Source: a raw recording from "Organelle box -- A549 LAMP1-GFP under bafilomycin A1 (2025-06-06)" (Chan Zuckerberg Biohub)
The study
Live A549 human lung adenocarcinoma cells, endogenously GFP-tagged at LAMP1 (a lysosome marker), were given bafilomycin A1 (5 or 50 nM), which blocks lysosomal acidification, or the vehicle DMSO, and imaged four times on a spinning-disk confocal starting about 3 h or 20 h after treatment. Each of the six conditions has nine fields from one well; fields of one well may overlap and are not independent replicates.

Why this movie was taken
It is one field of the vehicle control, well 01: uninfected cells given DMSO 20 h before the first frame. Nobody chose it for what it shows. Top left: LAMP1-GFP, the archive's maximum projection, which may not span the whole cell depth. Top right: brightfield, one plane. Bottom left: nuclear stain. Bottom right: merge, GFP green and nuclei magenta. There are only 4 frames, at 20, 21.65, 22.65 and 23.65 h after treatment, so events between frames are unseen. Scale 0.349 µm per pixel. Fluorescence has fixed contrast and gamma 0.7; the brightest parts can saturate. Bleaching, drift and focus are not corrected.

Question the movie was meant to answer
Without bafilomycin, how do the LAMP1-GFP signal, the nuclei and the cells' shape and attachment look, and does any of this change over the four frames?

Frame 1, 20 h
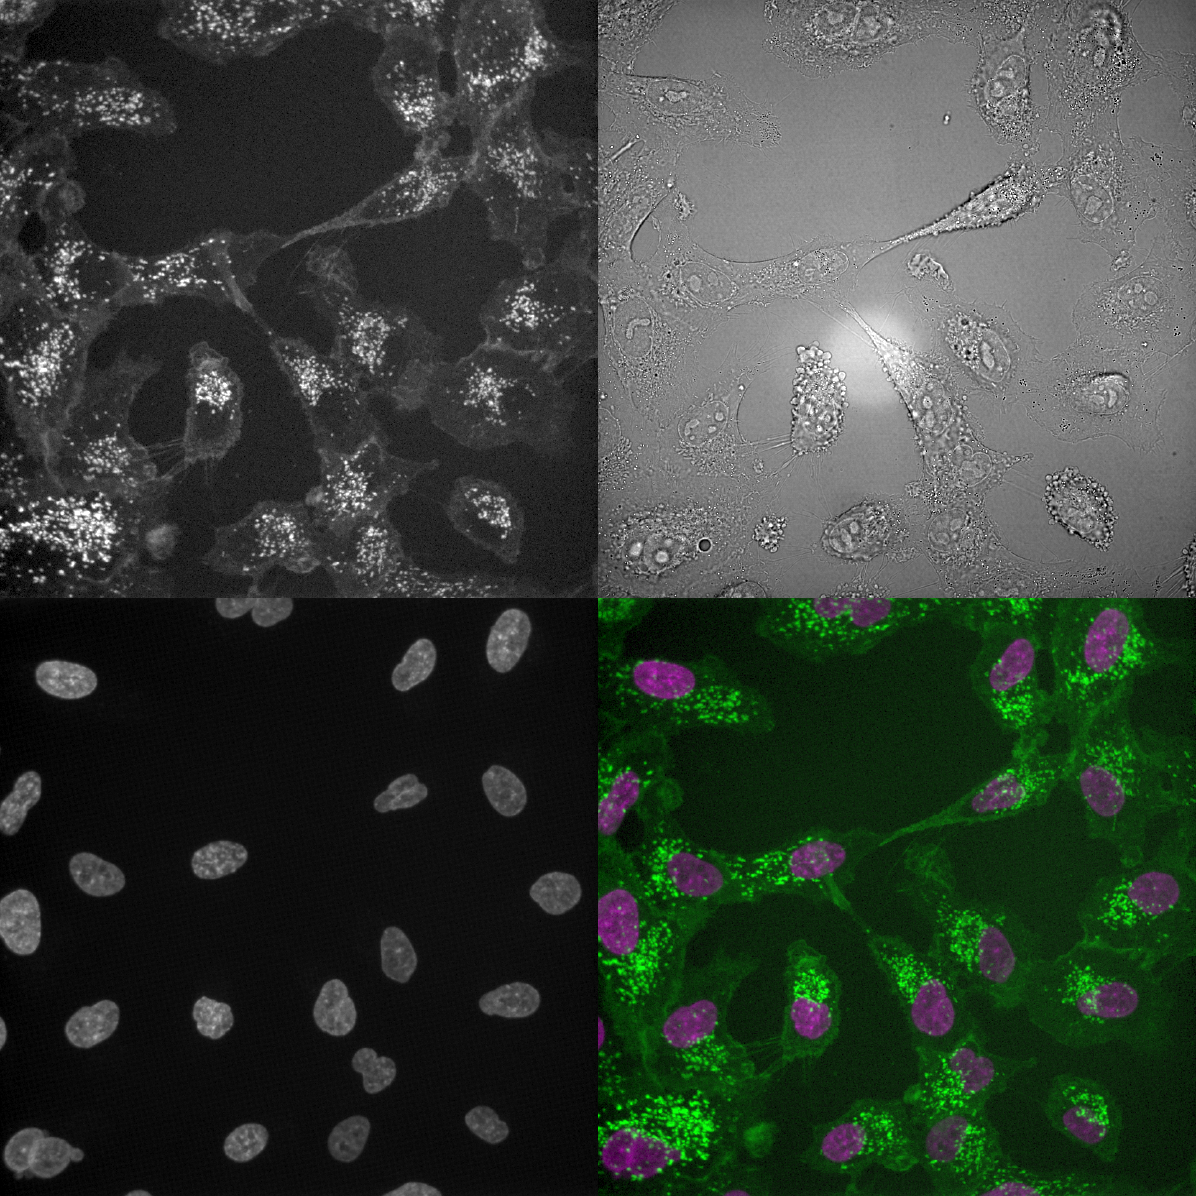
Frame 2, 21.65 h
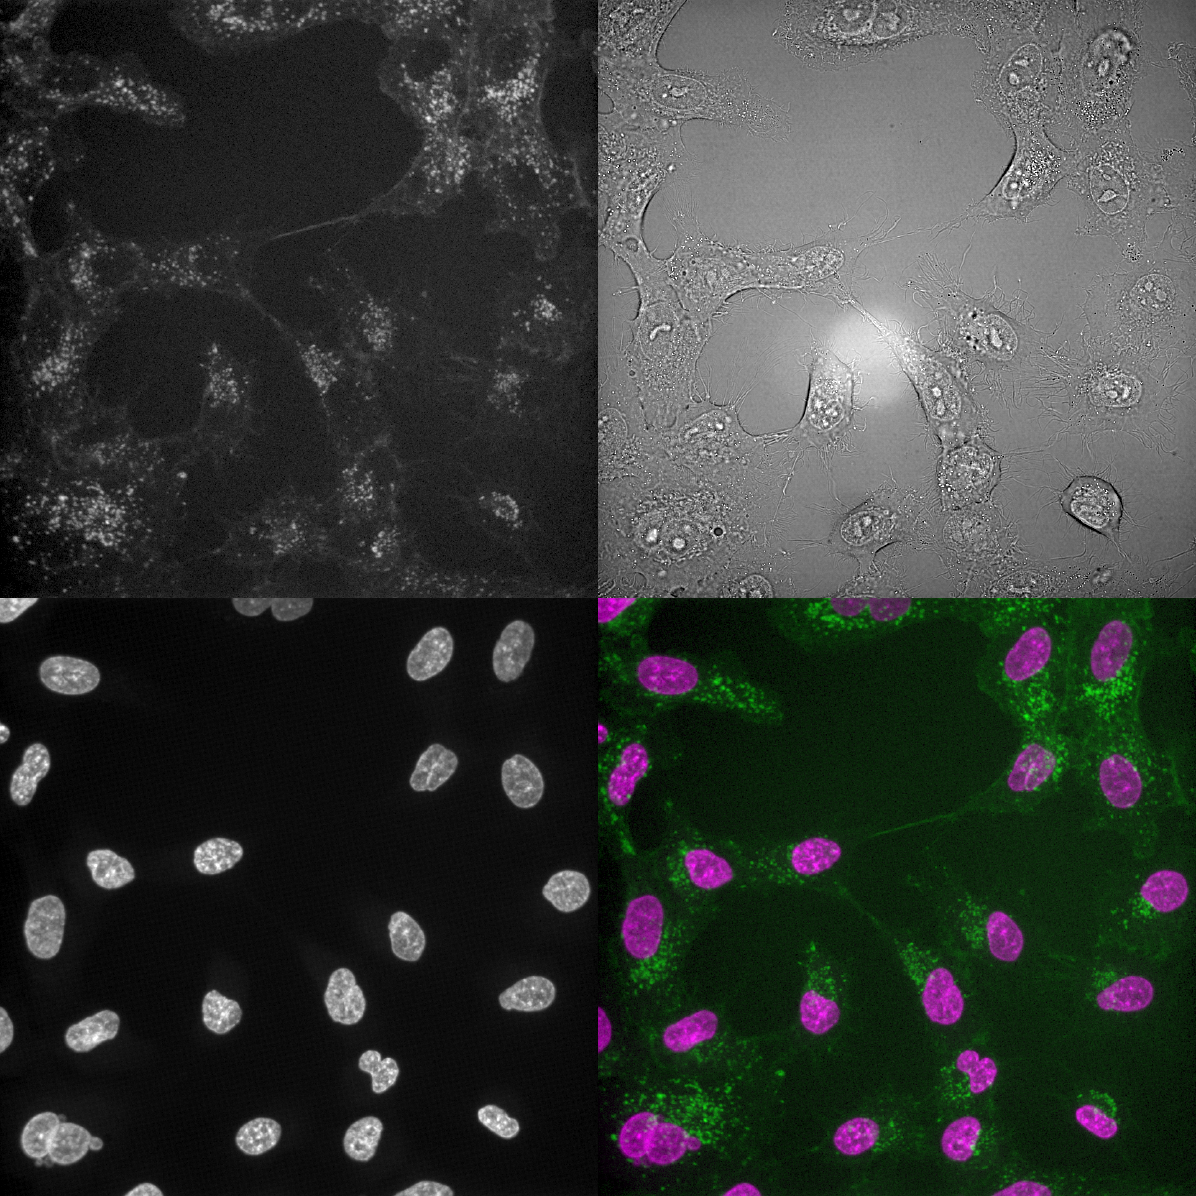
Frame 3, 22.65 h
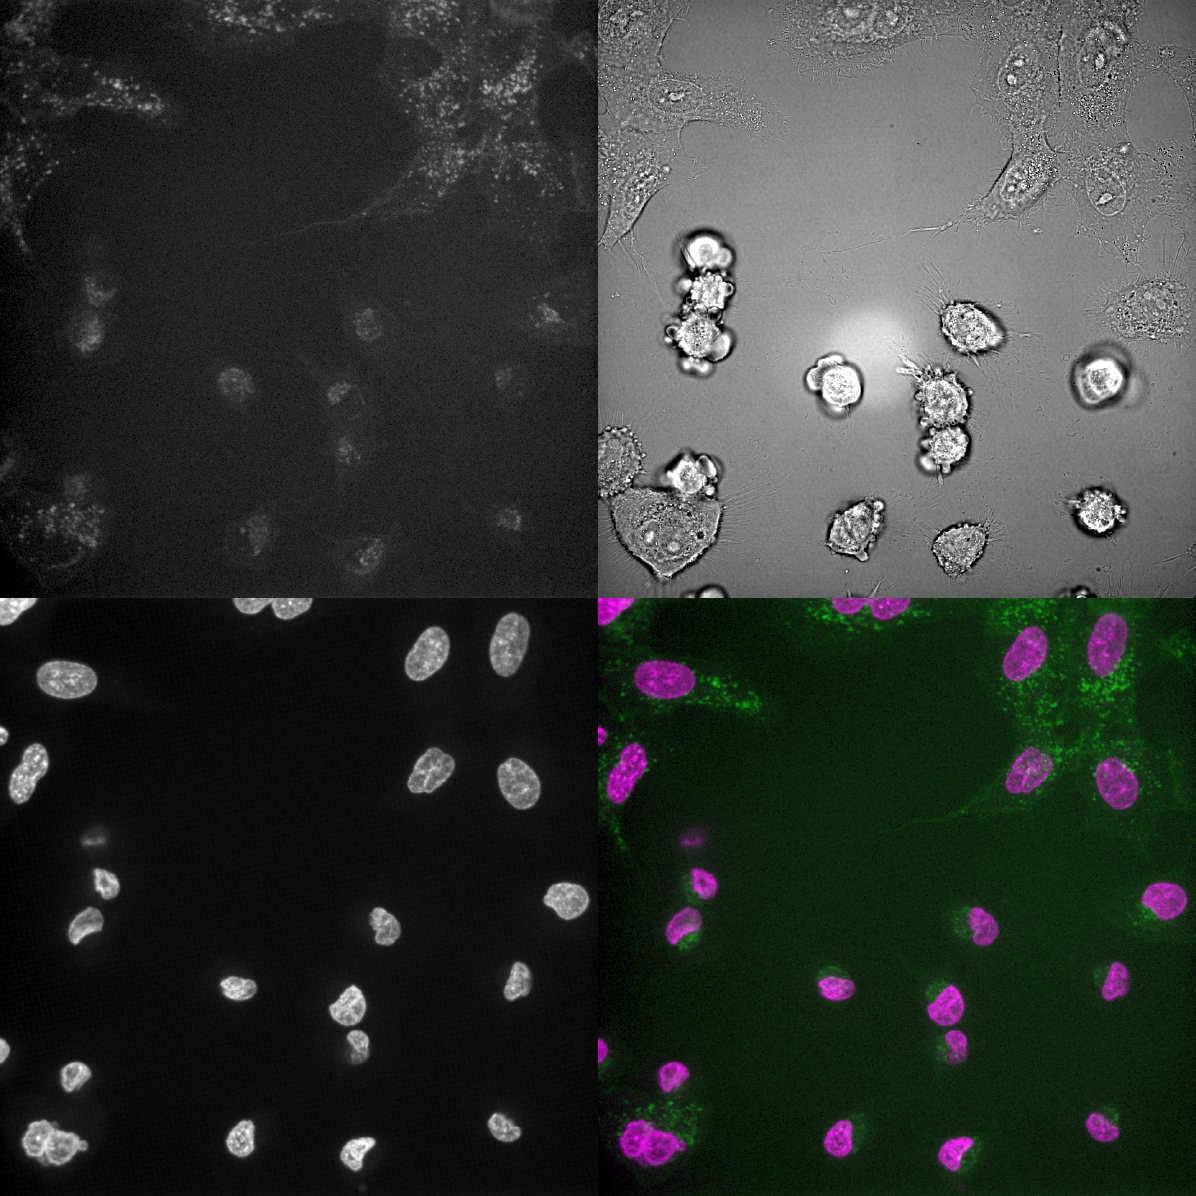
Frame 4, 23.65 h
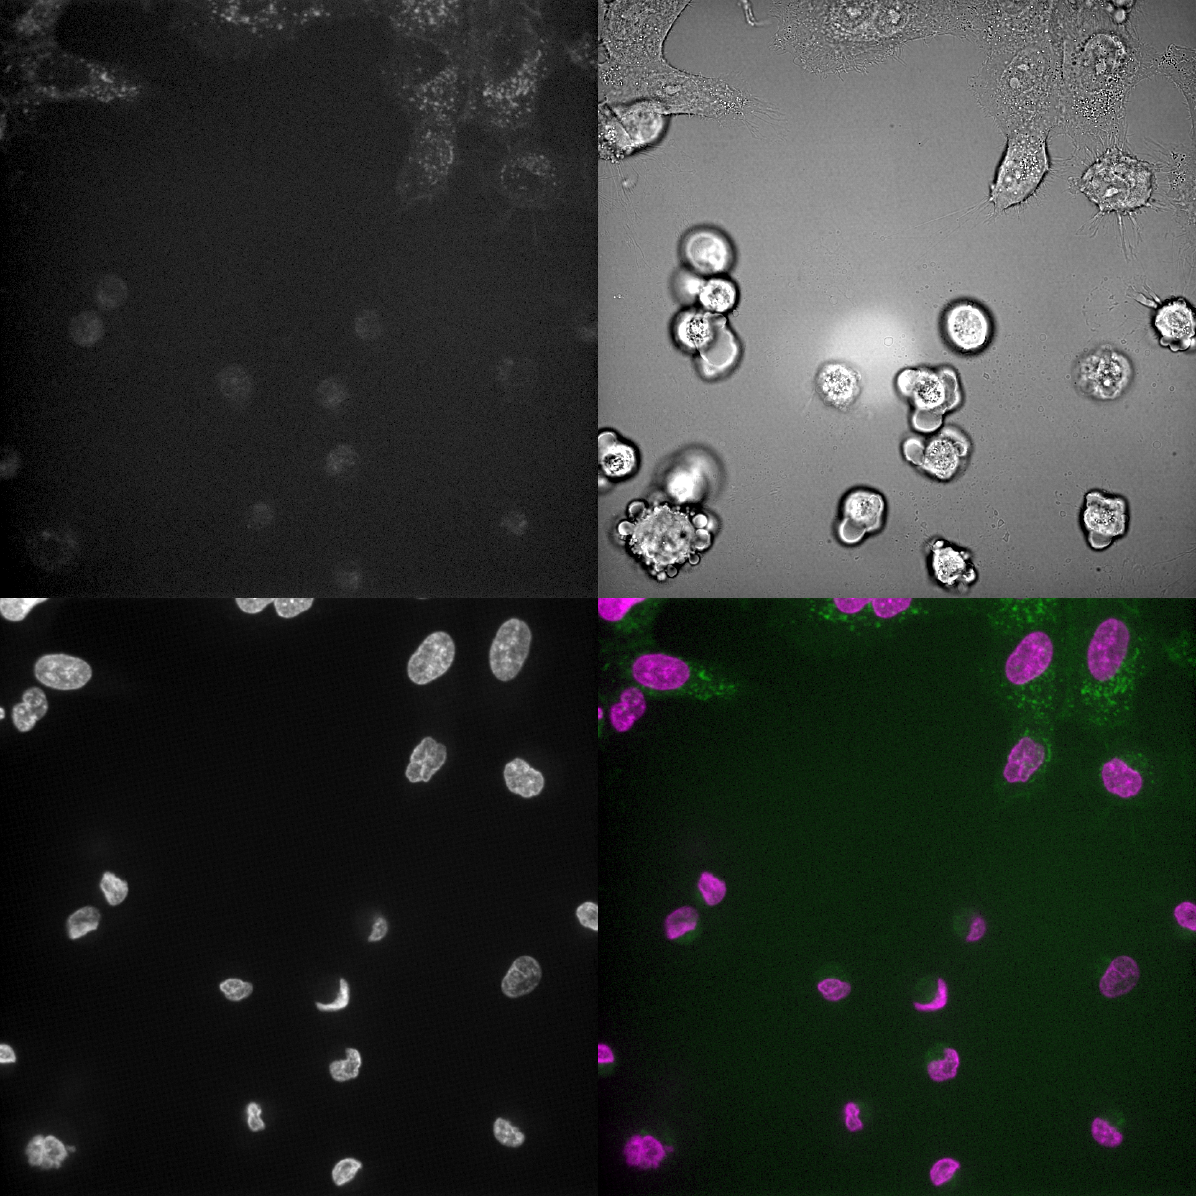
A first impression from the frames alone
Nuclear stain brightens most where light exposure is probably highest, before cells round. Frames and earlier measurements: between 20 and 21.65 h nuclei brighten, about twofold in the lower part, without shrinking, while LAMP1-GFP dims most in that same part. Bleaching alone should dim the dye, and continued passive loading alone should be similar across the field. Inference: light stress may raise dye entry, reduce its efflux, or open chromatin to the dye, so brightening could be an early sign of which cells later round. Dye-efflux pumps are known in A549 cells for some Hoechst-type dyes, but the dye here is not named. Focus change or uneven illumination could contribute.

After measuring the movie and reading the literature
Dim nuclei brighten in steps during repeated imaging
In six repeatedly imaged fields of lung cancer cells, 59 of 63 weakly stained nuclei became at least 1.5 times brighter, usually in one step, but the brightening did not mark which cells would later round, and light as its cause is untested.

Two limits come first. There are no unexposed cells and no full exposure map, so light as the cause is untested. And the test of brightening as an early sign of rounding came out negative.

What is seen: between 20 and 21.65 h, nuclei of still-spread vehicle-treated A549 cells become about twice as bright (median x2.15, n=18) while LAMP1-GFP falls to 0.64. The rise is larger in the lower part (x2.24 against x1.89). Across six fields in three wells, 59 of 63 initially dim nuclei brightened at least 1.5-fold, and 44 of 53 fully tracked ones did so in exactly one interval. Timing differs: three overlapping fields at the first interval, two others mainly at the second, and a bafilomycin field gradually. Medians end at 103-124 units from 43-53, so dim nuclei fill towards a similar level and bright ones have little left to gain.

Could processing do it? Unchanged nuclei in the same frame and equally sharp edges argue against lamp, display and gross focus. Visibly shrinking nuclei gained only 12% in mean stain. But the projection of the nuclear panel is unstated, and total dye in 3D was not measured.

Is light the trigger? Evidence is mixed. Cells inside two or three opened fields lost more GFP and ended brighter (p=0.0003, 0.007), x1.23 at equal starting stain (p=0.006). Yet their fold-change and gain were no larger (p=0.52, 0.47), and at the second interval two fields doubled without losing more GFP than the bafilomycin field, which barely rose. Counts are lower limits and cells of a well are not independent. I give imaging stress 45% and uneven light-independent loading 30%.

Rounding follows exposure (8/27, 10/14, 3/4). Brightening adds nothing detectable: among multiply exposed cells 9/12 brightened and 3/4 others rounded, among singly exposed 6/16 and 1/7. Of 17 late brighteners, two shrank within an hour.

Mechanism is inference. The nearest opened paper shows efflux sets Hoechst level in A549, but in a minority of cells; blocking efflux did little in the lung adenocarcinoma lines of another. What is new is only the stepwise filling during imaging. Unexposed wells, an efflux inhibitor, a histone marker and z-stacks would decide. Practically, nuclear-stain intensity in these movies should not be read as DNA content or compaction.

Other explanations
1. Dye loading that continues without light, with timing that differs between places (about 30%). For: a similar end level in all fields; weak tie to exposure count; gradual rise in 2_001002. Against: a flat interval followed by doubling in 002002 while another part of the same well doubled earlier.
2. Chromatin opening or photochemical change of the dye (about 10%). Not separable. The same nuclei in overlapping fields of one round differ in median by only 3-17% in frames 1-2, against an instant jump.
3. Recovery from earlier dye bleaching (about 5%). Against: that same small difference; dim nuclei of late fields stay dim for an interval.
4. Compaction, focus, projection, lamp or display (about 10%). Against: shrinking nuclei gained x1.12, edges equally sharp, unchanged nuclei in the same frame. For: the nuclear projection is unknown and areas fell 12% in the lower part.
5. Loss of ABCG2-type efflux is one form of the main explanation. For: A549 has dye-effluxing cells. Against: these are about 2-20% of A549, while 59 of 63 dim nuclei brightened here; the dye is not named.

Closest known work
Nearest: PMC5113006 (opened at passages). Same: A549, cell-to-cell Hoechst 33342 level set partly by ABCG2 efflux. Differs: flow cytometry with an inhibitor, no light or time-lapse. Left as new: the stepwise filling of dim nuclei during imaging, in 59 of 63 cells.
PMC2247179 (opened at passages): verapamil rapidly raises nuclear Hoechst in a resistant small-cell lung line but not significantly in the adenocarcinoma lines, which weighs against a general efflux reading.
PMC7948979 (opened at passages): a potassium-channel route speeds Hoechst 33258 uptake in cervical cancer cells; no phototoxicity seen.
PMC6123973 (opened at passages): live Hoechst saturates, then changes marginally.
PMC11468280 and PMC3599614 (opened at passages): live Hoechst and toxicity; no nuclear brightening in the passages read.
PMC2234429 (opened at passages): side population sorted from A549.

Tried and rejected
Brightening as a predictor of rounding: negative for the ratio at three texture thresholds (p=0.97, 0.42, 0.23). The frame-2 stain level differed at two of them (p=0.015, 0.020; p=0.11 at the third), but not within exposure groups (p 0.20-0.83). Exposure count as predictor of fold-change or gain: negative. Lamp or display, gross focus, compaction and bleaching recovery: unlikely as main cause. 002002 could not be placed among the other fields. Tracking lost many cells in wells 02 and 04 (16 of 21 and 16 of 30 matched). The first overlap script printed nothing; a faster one replaced it. Five movies opened, the limit; other decoded folders were not used.

